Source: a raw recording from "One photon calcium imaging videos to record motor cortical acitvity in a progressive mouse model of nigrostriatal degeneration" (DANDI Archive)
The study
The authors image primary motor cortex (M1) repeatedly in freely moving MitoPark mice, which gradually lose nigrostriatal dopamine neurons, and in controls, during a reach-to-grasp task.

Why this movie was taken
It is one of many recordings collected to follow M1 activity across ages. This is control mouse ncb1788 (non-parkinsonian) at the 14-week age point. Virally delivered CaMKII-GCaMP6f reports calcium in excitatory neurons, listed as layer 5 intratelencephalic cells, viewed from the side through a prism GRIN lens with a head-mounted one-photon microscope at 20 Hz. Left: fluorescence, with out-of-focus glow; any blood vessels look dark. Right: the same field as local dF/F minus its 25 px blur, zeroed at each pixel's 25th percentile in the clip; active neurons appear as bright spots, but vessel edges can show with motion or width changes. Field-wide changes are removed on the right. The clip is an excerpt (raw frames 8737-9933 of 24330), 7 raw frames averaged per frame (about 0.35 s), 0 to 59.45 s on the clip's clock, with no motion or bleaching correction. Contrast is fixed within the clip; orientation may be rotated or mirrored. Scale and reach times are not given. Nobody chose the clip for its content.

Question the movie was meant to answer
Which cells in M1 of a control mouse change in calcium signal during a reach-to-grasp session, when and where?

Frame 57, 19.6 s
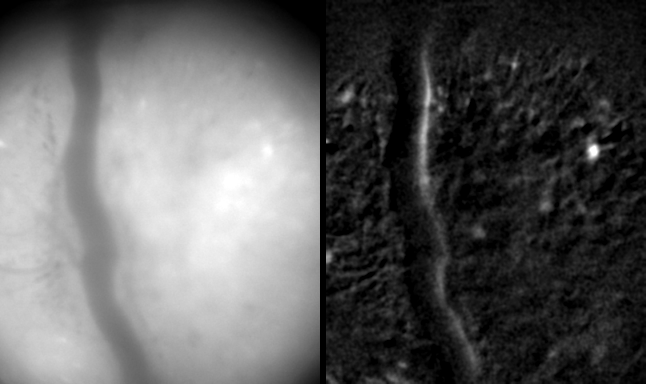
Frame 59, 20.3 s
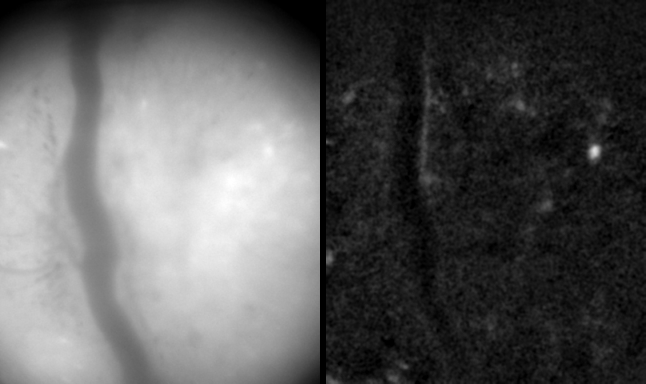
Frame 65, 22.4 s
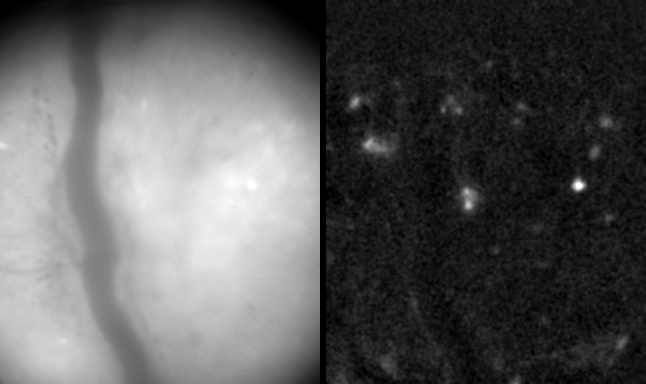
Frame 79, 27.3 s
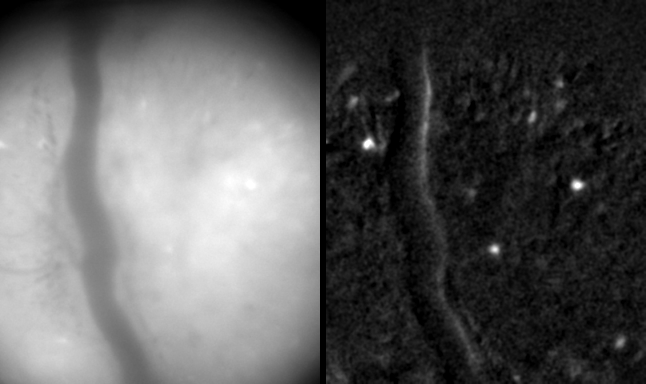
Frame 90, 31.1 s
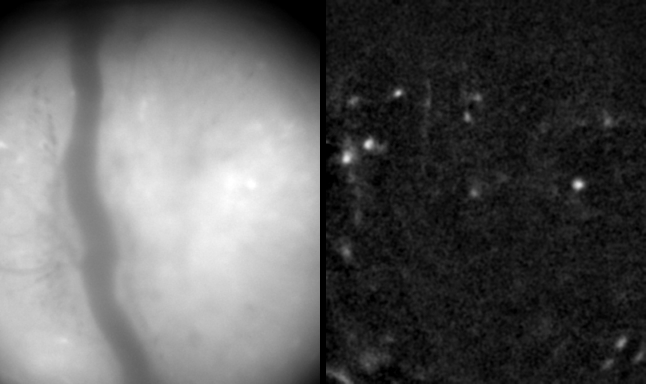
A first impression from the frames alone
Two separate ensembles recur in the same order with similar spacing: A, B, A, B. Seen: group A peaks near 19.2 and 43.0 s. Group B is active around 32-35 s and 56-59.5 s; its lower near-side cell peaks near 34.6 and 57.4 s. Four B positions match between episodes: upper near-side, lower near-side, vessel-side, and a far-side cell a little farther from the vessel. A to B takes about 15 then 14 s, and each group repeats after about 23-24 s. Inference: this could be a trial-like behavioural cycle with separate cell sets for different phases. Limits: there are only two cycles, B members do not switch on together (the upper near-side cell is late in the second episode), and no B event is evident near 11 s, where strict periodicity would put one.

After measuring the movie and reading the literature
Two motor neurons co-fire twice; no proven cycle
In a one-minute clip of mouse motor cortex, two distant neurons brighten together twice, 24 seconds apart, but of the four cells said to follow them only two clearly repeat as a pair, and alternating patterns like this also turn up in most time-shuffled versions of the data.

The deciding test, ordering events over the whole session against reach video, cannot be run here. The claim that two separate cell sets take turns rests on two episodes of each in one 59 s excerpt, and the tests I could run do not support it.

Group A holds up: 2 of 2 named cells. Two compact neurons about 141 px apart peak together at 19.2 and 43.0 s, with repeating footprints (r 0.96, 0.94) and a correlation (0.77) that no circular shift reaches (best 0.45). Moving a static image by the measured displacements yields only about 0.1% at these cells, against 6.4% and 2.8% seen, while reproducing the vessel edge (r 0.98). Small shifts accompany A's rise; the clip's two largest displacements follow its peaks by 0.4-0.8 s. That suggests a repeated movement, but 17% of windows have an equally good waveform match somewhere and the count of cells preceding both displacements is not significant (p = 0.097). Cause is untested.

Group B holds for 2 of 4 named cells. The lower near-side and vessel-side cells recur together (r 0.74). The far-side member is two foci (footprint r 0.44). The upper near-side cell fires in many bouts, including A's times, and its order relative to the lower cell reverses. Other ROIs do have onsets in both B windows, so B may be larger than this pair.

The alternation is weak. Two groups firing twice alternate about half the time; the interval match has a 4-7% chance before selection. ABAB motifs occur in 95% of shifted surrogates and 98% of those preserving co-active clusters; distinct motifs number 12 against 6.5-8.1 (p = 0.12, 0.17). Against this reading, raw counts exceed full shifts in 4 of 4 movies, exceed one cluster-preserving null here (p 0.02-0.04), and exceed both in rec_16238380. Some ordered structure may therefore exist, but it is not specific to this A and B. Population similarity shows no 23-24 s lag; a 38 s lag is stronger and unexplained.

Averaging and projection do not create the spots, but the short excerpt limits the count to two and lets a chance order look like a cycle.

The source preprint, the nearest paper, reports clusters with different peak times around self-initiated reaches and correlated IT cells. Stable IT movement coding, recurring ensembles and premotor cells are described elsewhere. What remains as new is only an unproven 15 s / 24 s alternation.

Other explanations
1. True trial-like A-then-B cycle with separate cell sets (about 12%). For: similar A-to-B spacing (15.4, 14.4 s); interval agreement 4-7% by chance before selection. Against: two cycles only; B displacement traces do not match (r 0.31 and -0.59); the upper B cell rises at A times; no 23-24 s population lag; no B event near 11 s; the task is self-initiated, so no fixed interval is expected.

2. A structured repeat of ordered activity without a fixed cycle, e.g. repeated actions (about 10%). For: excess ABAB counts, strongest in rec_16238380, and the 38 s lag. Against: distinct motifs not significant in this clip; 38 s is not the reported spacing.

3. Motion or vessel artefact (under 2%). Tested: moving a static image by the measured displacements gives at most 0.22% at the A and B cells, against 2.8-12.7% seen; at a vessel edge, the positive control, it gives 2.2% and r 0.98 with the real trace.

4. A1 and A2 are one source or scattered light (under 4%). Against: 141 px apart, compact separate footprints, different decays and half-rises.

5. Even the co-firing within pairs is coincidence (about 5%). For: pairs chosen from thousands, two events each. Against: checks.

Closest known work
Nearest: PMC13252005 (source; opened). Same: same data set, M1 cells grouped by timing around reaches, correlated pairs. Differs: aligned to grasp on a scale of seconds; no A-B-A-B alternation in the passages read. Left as new: only an unproven 15 s / 24 s alternation.

PMC10601372 (opened, selected passages). Same: a subset of L5a IT neurons in M1 stably represents a self-initiated forelimb movement, with peak times spread across it. Differs: head-fixed lever pull, two-photon.

PMC8376248 (opened, selected passages). Same: co-active ensembles recur in spontaneous and evoked activity; circular-shift surrogates. Differs: visual cortex layer 2/3; no ordered pair of ensembles in the passages read.

PMC6557893 (opened, selected passages). Same: motor cortical cells active before voluntary movement in mice. Differs: both hemispheres viewed from the surface, hindlimb movement.

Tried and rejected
- Motion artefact: rejected by the motion-only simulation with a working positive control.
- My first wording that A rises before the brain moves was too strong: smaller displacements (up to about 0.4 px) accompany the rise; only the large ones follow the peak.
- 23.8 s population lag: not found; the same profile detects a 38 s lag at z = 4.0, which I did not follow up.
- Four-member B: rejected for the far-side and upper near-side cells.
- Cells preceding both largest displacements: 3 v 1.1, p = 0.097; p = 0.20, 1.0 and 0.58 in the other movies. A 1.75 s window missed the A cells, so its zero does not count; I widened the window to 2.45 s after seeing that.
- Processing: local background subtraction can make dark rings, not compact repeated bright spots at matched times; this part is inference. Averaging 7 raw frames (0.35 s) hides order within a frame. The 59.45 s excerpt limits A and B to two episodes, cuts off the upper B cell's second rise and helps make a chance ABAB look complete. 8-bit frames limit weak cells.

